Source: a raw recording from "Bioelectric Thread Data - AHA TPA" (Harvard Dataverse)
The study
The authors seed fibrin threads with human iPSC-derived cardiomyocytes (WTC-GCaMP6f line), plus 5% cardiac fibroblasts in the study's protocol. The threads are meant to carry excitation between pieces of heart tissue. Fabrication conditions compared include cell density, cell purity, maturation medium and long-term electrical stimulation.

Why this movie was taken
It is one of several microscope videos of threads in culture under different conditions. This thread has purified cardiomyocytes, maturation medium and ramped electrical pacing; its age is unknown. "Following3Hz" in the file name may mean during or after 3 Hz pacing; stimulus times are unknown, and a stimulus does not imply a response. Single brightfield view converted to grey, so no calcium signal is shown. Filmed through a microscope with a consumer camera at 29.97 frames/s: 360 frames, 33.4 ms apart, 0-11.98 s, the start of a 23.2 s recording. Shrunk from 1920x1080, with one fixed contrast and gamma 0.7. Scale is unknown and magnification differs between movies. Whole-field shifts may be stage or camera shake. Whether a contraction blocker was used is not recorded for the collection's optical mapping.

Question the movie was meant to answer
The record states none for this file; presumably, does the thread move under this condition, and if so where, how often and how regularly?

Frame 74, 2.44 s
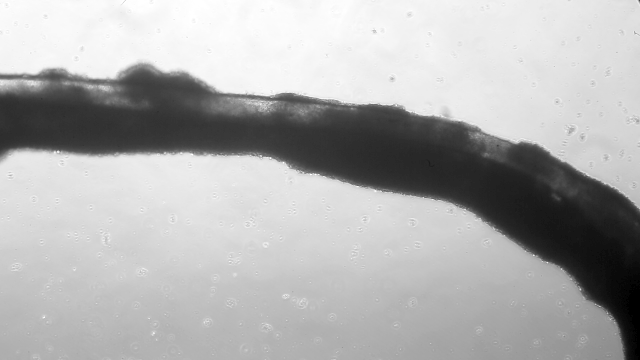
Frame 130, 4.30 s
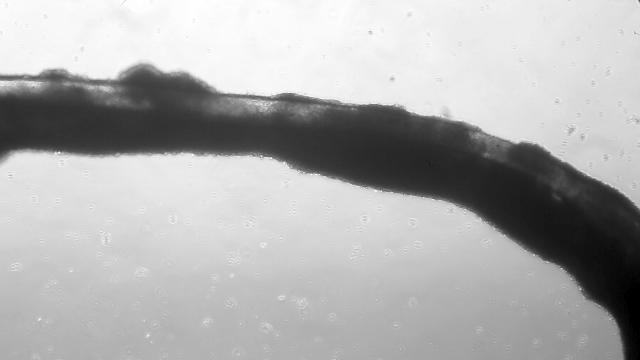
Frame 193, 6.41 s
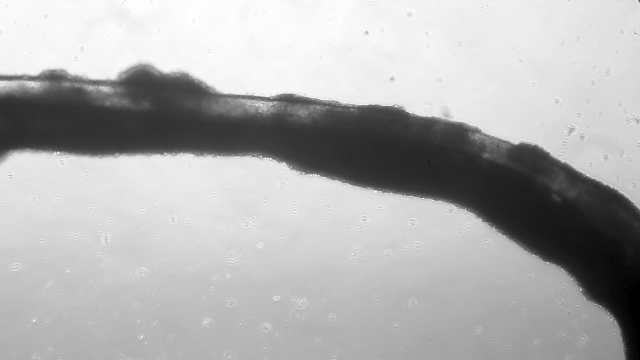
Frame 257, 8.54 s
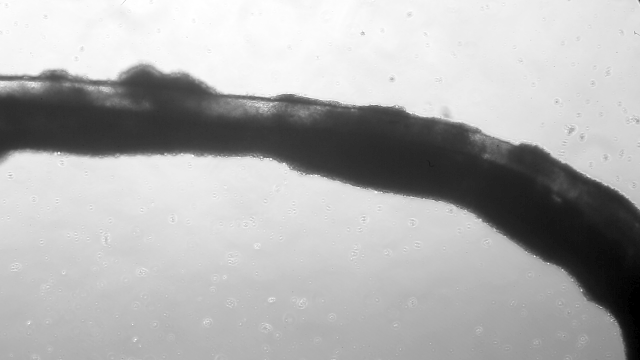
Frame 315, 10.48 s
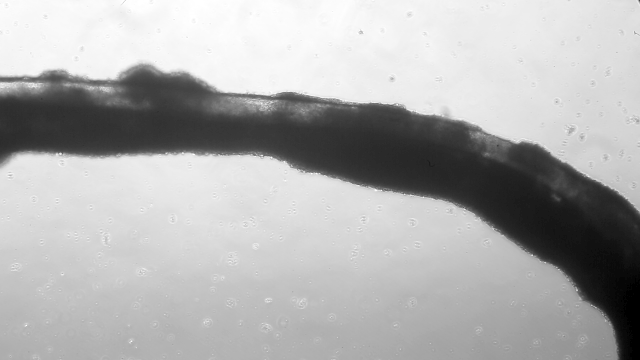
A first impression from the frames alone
Alternating size and alternating lag may be one phenomenon: a half-rate movement added to a full-rate one. The notes treat the size alternation and the alternating limb lead (about 100 ms after large rises, near zero after small ones) as separate puzzles. If the straight end moves as a 2.8 Hz component shared with the limb plus a 1.4 Hz component peaking with each large rise, its low points must come late after large rises and early after small ones. Low points in the notes do so: about 200 ms after the large peak at 3.94 s but about 130 ms after the small peak near 3.57 s. A simple two-cosine sum matched to the roughly 2:1 fall sizes predicts about 200 and 160 ms, so it explains part of the changing lag without any change in conduction. The remainder is near the 33 ms frame interval. Inference: a half-rate source acts mostly at or beyond the straight end.

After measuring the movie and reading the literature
Half-rate motion explains alternating beat lag in thread
In one film of a heart-cell thread moving 2.8 times a second, an added movement at half that rate accounts for why the left end lags the right limb by about 90 ms after big beats but hardly at all after small ones, though what drives the added movement is unknown.

The main limits first. This is one thread in one movie. Nothing here measures conduction, and the cause of the half-rate motion could not be tested. Four other movies beat far too slowly to serve as repeats.

Both alternations in the first reader's notes are real. The thread moves at 2.797 Hz with a second movement at half that rate: 1.17 px against 2.00 px at the straight end. The background does not share it. The end's low point follows the limb's by 88 ms after large beats and 6 ms after small ones, and all 32 of 32 adjacent pairs agree. Subtracting only the 1.4 Hz cosine gives 60 and 66 ms, with 5 of 32 pairs still differing by more than a frame. It also works when the cosine is fitted on one half of the movie and removed from the other. A separate feature tracker agrees less perfectly, with 8-9 of 32 pairs still over a frame. The end's component matters: removing the limb's alone leaves 68 ms. The reader's two-cosine sum gives 45 of the 82 ms; the non-sinusoidal full-rate shape is inferred to supply the rest.

The suggested test is weaker than it looks. Simulated alternating delays are often cured by the same subtraction (8 of 14), as are simulated local alternans (21 of 37). What separates them is waveform: the 4.2 Hz part is 0.07 px, against 0.48-0.96 px for every matching delay simulation and 0.10-0.69 px for fixed-shape alternans. So nothing here requires conduction to alternate, but a small alternation is not excluded. The end's low-to-low intervals also keep a 42 ms alternation.

The proposed source at or beyond the straight end is only partly supported. Half-rate motion is largest at the left edge, but the limb has 64% as much with opposite sign. Fourteen features fit a see-saw about x=517 better at 1.4 Hz (88% leave-one-out) than at 2.8 Hz (29%). It is not truly rigid: 8 of 14 features deviate by more than a third of their motion, and the left 140 px keeps half-rate strain. Passive tilting by tissue out of view, answering 2:1 or alternating near its rate limit, is a reasonable inference at even odds. Local alternans with changing twitch duration remains a serious rival.

The record does not report this and no source paper was found. Alternating contraction in human iPSC heart tissue is already known (PMC11666346). What is left is a caution: half-rate motion of a free thread can resemble an alternating delay. A calcium movie with both attachments in view would decide the cause.

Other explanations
(a) Alternating conduction delay alone (0.07): 60 simulations, 14 match the raw lag; all 14 have 4.2 Hz parts of 0.48-0.96 px against 0.07 measured; 8 of 14 are nonetheless cured by the subtraction. A small delay alternation, below about one frame, is not excluded.
(b) Local alternans within view (0.35 as the half-rate source): of 240 simulations with one twitch shape scaled large/small, 37 match the 1.4 Hz size; 1 of 37 has a 4.2 Hz part as small as 0.1 px, and their low-point intervals alternate by 17-48 ms against 108 ms measured; but 21 of 37 are also cured by the subtraction. So fixed-shape alternans fits poorly; alternans that also changes twitch duration was not simulated and stays open. The left 140 px changes length at half rate by 0.22 px, half its full-rate value, which favours this rival.
(c) Stage shake or flicker (<0.02): background still at 1.4 Hz.
(d) Circular arithmetic: removing all odd half-rate harmonics must abolish mean alternation; with a tiny 4.2 Hz part, removing 1.4 Hz nearly does so too. The held-out halves show a stable component, not its cause.
(e) Passive mechanical subharmonic, or out-of-plane tilt seen in projection (0.1): not testable here.

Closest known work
Nearest opened: PMC11666346 (passages read), alternating strong and weak contraction in hiPSC-cardiomyocyte sheets, in force and calcium, under isoproterenol at 1.5 Hz. Same: beat-to-beat alternation in human iPSC heart tissue. Differs: drug-induced, no thread, and no regional lag or rocking in the passages read. Left as new: only the regional timing account in a thread.
PMC6004416 (passages read): hPSC cardiomyocytes on fibrin microthreads, about 0.8-1.1 Hz, strain by speckle tracking. Same: preparation and motion tracking. Differs: slower; no alternation in the passages read.
PMC8828044 (not opened; abstract opening): asymmetrically paced fibrin heart tissue, dyssynchrony; no half-rate motion in the opening.
PMC5655020 (not opened; abstract opening): spatially discordant voltage and calcium alternans in rabbit hearts; electrical, not motion.

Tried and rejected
Iterative gradient tracking of small patches gave inconsistent signs and large residuals; replaced by template matching (minimum correlation 0.985). A background-shift attempt failed on a software error and was redone. Width at x=74 came from a bad upper-edge point; elsewhere at x 122-403, 0.03-0.28 px at 1.4 Hz. Extra event times in purified day 5 are two lobes of one movement. My first statements that simulated delay alternans is never cured by the subtraction, and that the thread rocks almost as one stiff piece, did not survive a check and are withdrawn.
Processing: grey conversion, shrinking and gamma cannot make a half-rate rhythm. The 33 ms frame interval limits single lags, but 32 of 32 pairs agree. Cycle averaging did not create it, since events were timed singly. Only the first 12 of 23.2 s was seen, and the view is a 2D projection cropped at both ends.

